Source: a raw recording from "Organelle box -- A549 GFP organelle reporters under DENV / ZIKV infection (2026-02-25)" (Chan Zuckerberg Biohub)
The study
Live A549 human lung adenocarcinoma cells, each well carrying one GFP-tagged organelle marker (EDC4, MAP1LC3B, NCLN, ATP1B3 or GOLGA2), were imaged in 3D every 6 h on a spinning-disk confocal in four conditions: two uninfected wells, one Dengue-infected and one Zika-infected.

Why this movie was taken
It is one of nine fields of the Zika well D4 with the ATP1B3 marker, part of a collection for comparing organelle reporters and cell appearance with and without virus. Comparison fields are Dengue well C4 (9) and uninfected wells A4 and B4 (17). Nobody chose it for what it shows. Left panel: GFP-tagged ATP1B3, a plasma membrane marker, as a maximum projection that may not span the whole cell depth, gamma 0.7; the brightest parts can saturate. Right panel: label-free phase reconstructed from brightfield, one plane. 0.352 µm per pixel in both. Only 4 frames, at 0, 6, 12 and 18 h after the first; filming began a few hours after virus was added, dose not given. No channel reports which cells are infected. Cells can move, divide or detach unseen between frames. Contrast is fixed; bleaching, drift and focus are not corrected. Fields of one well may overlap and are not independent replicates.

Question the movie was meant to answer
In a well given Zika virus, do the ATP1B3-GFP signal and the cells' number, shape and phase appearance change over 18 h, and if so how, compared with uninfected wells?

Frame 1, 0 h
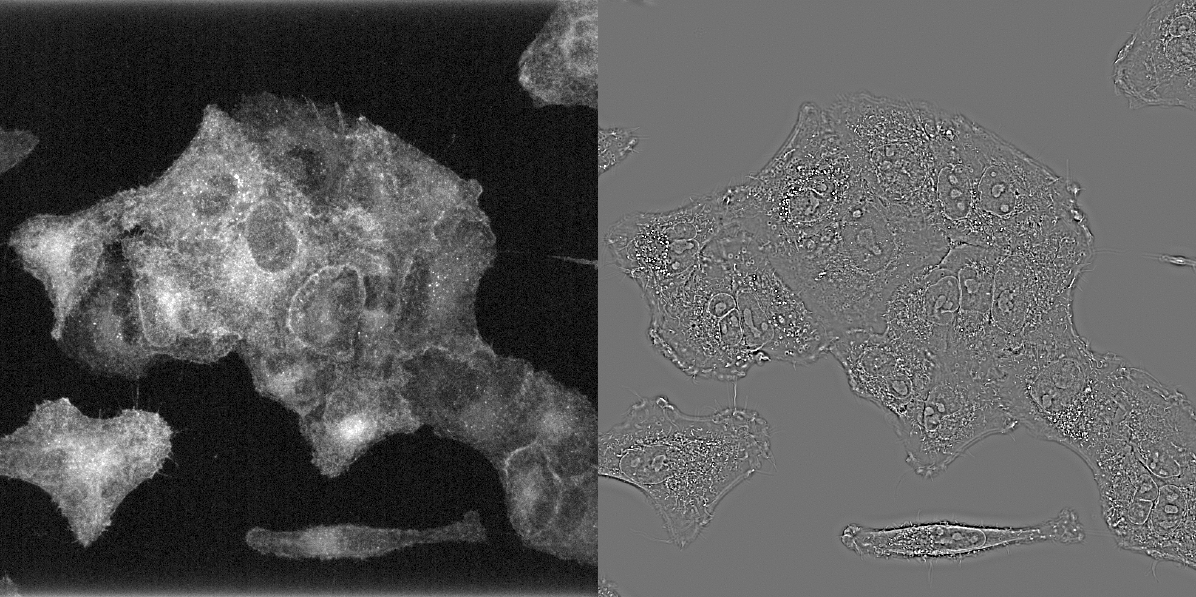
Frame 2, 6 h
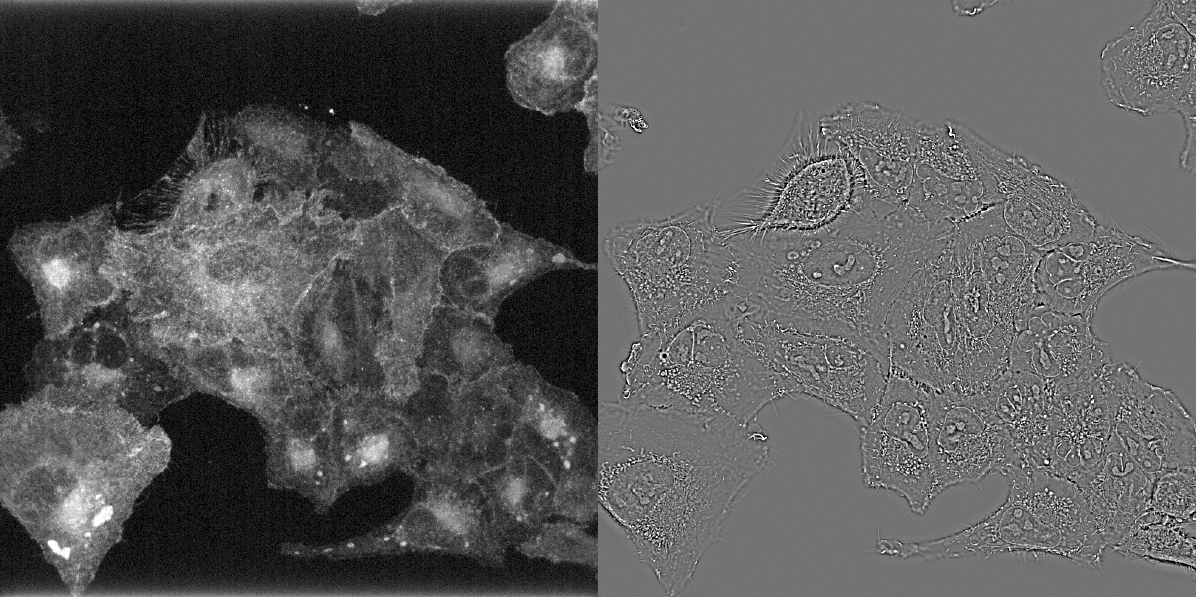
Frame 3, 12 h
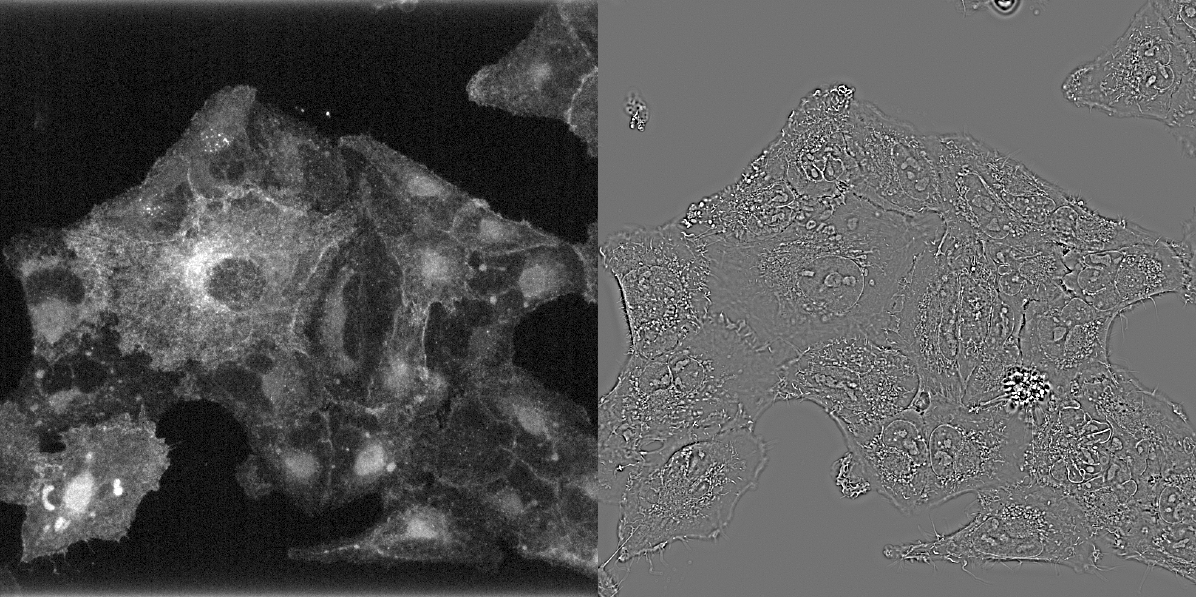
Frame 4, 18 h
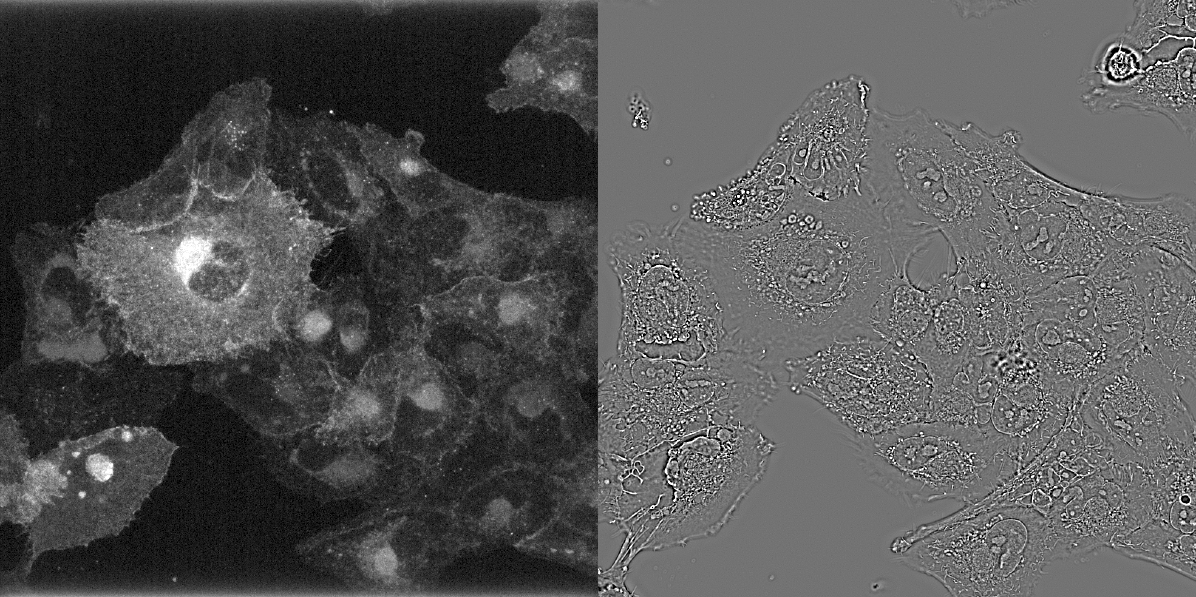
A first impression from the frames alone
Central cell condenses a diffuse pool into a crescent and then a compact near-saturated mass while keeping its surface pump. Frames show diffuse perinuclear signal at 6 h, a crescent on one side of the nucleus at 12 h and a compact, near-saturated mass at 18 h, while the surface stays bright and its neighbours dim. Storage without surface loss argues against simple diversion of a fixed pool in this cell. Inference: continued high synthesis may exceed ER or Golgi capacity, or remodelled ER, swollen Golgi or recycling endosomes may gather around the centrosome. One-sided clustering of Zika replication membranes in A549 cells is known from other work, but no viral marker is present here.

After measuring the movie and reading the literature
Sodium-pump tag condenses beside nucleus in Zika-well cell
In a well given Zika virus, one large lung cell gathered its spread-out internal sodium-pump tag into a crescent and then a solid body about 15 µm across beside its nucleus while its surface stayed bright, which resembles the known one-sided clumping of internal membranes in Zika-infected cells, although neither infection nor the identity of the body was tested.

What cannot be tested comes first: the record has no viral, ER, Golgi or centrosome marker, so infection, organelle and mechanism are inferred.

What is seen is clear in one cell. At 6 h its internal ATP1B3-GFP is a diffuse cloud by the nucleus, at 12 h an open crescent, at 18 h a solid body about 15 µm across. Pixels above 0.7 of full scale went 0, 1068, 1126; solidity of the bright region went from 0.65 to 0.86 between 12 and 18 h. The peak is clipped (298 pixels). The surface fell only 5% from 6 to 18 h while the field mean fell 29% and a neighbour box 25%, though crowding affects both. A single-plane phase patch matches the mass (SD 28.5 against 44.9), so projection or saturation did not create the body. Projection could have created the nuclear notch, and clipping exaggerates the body's evenness.

A second bright cell, in another field of the same well, follows a similar course with its surface kept (linked by eye), but without the smooth phase patch. Across fields at 6-18 h, 55 of 183 peaks are compact and sharp in Zika, 8 of 55 in Dengue and 11 of 156 in uninfected wells. Among printed bright-surface entries, 7 of 41 Zika, 3 of 12 Dengue and 0 of 32 uninfected pass a cut-off chosen after looking. So bodies are commoner in the virus wells, not exclusive to them. Against the reading: one Zika field has no passing entry, counts fall after 12 h in two of three Zika fields, one uninfected peak passes on contrast and solidity but is diffuse, and the 12 h crescent alone is no sharper than an uninfected one. There is one Zika and one Dengue well, and peaks are pooled over frames.

The favoured explanation (about 65%) is gathering of ER membrane into the main flavivirus replication compartment, with internal ATP1B3 carried along. Nearest known work, opened, shows ER clusters in live Zika-infected HeLa cells merging into perinuclear bodies of 50-300 µm2; this one is 171 µm2, and another cell here goes from clusters to one round body plus specks. One-sided clustering is reported in about 80% of Zika-infected A549 cells by 24 h. Beta-subunit retention in the ER under other stress is known. The first reader's continued over-synthesis is not needed, because perinuclear signal stayed flat.

What remains new is only the cargo, the tagged pump subunit in such a body with the surface pool kept; searches found no report of it.

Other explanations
1. Swollen or clustered Golgi or recycling endosomes holding the pump (about 15%). For: juxtanuclear; Golgi associates with the Zika compartment. Against: a solid 15 µm body (core CV 0.08, but clipped); Golgi reported barely visible in Zika-infected glioblastoma cells (abstract only). Needs GM130/Rab11, not available.
2. Aggresome or ER body of misfolded or unassembled over-expressed beta subunit, caused by stress or over-expression and not by replication membranes (about 12%). For: over-expressed unassembled beta subunit is known to stay in the ER, and Zika itself triggers an aggresome response in A549, so this overlaps with the best explanation. Against expression alone: 0 of 32 printed uninfected bright-surface entries pass (55 further uninfected entries were not printed).
3. Ordinary perinuclear secretory pool, shape or cell-cycle change (about 7%). For: un1_8 shows one-sided crescents at 12-18 h and uninfected compact peaks are 11 of 156. Against: by eye those stay graded; main 18 h mass has contrast 2.83, sharpness 0.110, solidity 0.91.
4. Projection, saturation, focus, bleaching or drift (about 1% for the whole event). Saturation clips the peak and exaggerates its uniformity; projection can create the nuclear notch. Neither explains the single-plane phase zone or an increase while the field dims.

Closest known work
Nearest: PMC10754076 (opened): live ER imaging in Zika-infected HeLa cells; many ER clusters grow, merge and converge into a perinuclear main compartment of 50-300 µm2, rising from 16 hpi; Dengue too. Same sequence and size. Differs: an ER marker, HeLa, viral proteins stained, no surface pump.
- PMC13288479 (opened): in A549, about 80% of Zika-infected cells have one-sided replication vesicles by 24 hpi, with modified ER at the centrosome in a vimentin cage. Same cell line and virus; passages read use fixed-cell staining; no sodium pump in them.
- PMC11915877 (opened): JEV NS1 concentrates ER into a perinuclear body, A549 included. Different virus.
- PMC13517270 (opened): Zika/NS3 compartment beside the nucleus with ER; Golgi and centrosome associated.
- PMC7073107 (opened): sodium-pump beta subunit retained in ER of alveolar/A549 cells under high CO2, with surface loss. Same protein family, no virus.
- PMC7363852 (opened): pump inhibitors block Zika; no pump localisation in passages read.
- PMC7708840 and PMC8435300 (abstracts only): Zika-induced dense ER matrix; deranged ER factories.
Left as new: only the cargo (GFP-tagged ATP1B3) in such a body with its surface pool kept, in two cells followed by eye.

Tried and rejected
- First-reader claim that surface retention argues against diversion of a fixed pool: not supported; summed perinuclear signal was flat.
- Phase texture as a general signature: rejected. Among contrasting solid peaks at 18 h the ratio is below 0.75 in 19% of 31 Zika, 17% of 6 Dengue and 0 of 18 uninfected peaks, but also in 20% of 10 Dengue and 12% of 8 uninfected peaks at 0 h; overall medians already differ at 0 h (Zika 1.17, uninfected 1.42). The ZIKV_8 match has 1.10.
- 'None in uninfected' (first draft): narrowed, since a check counts 11 of 156 there.
- 'Rises with time' (first draft): narrowed; body counts fall after 12 h in 2 of 3 Zika fields.
- Detector limits: a check also marks small specks and, in Dengue at 18 h, cell junctions; counts are not cells.
- The 0 h annulus (0.361) includes other cells and was not used.
- A check printed at most four entries per frame; the rest were not inspected.

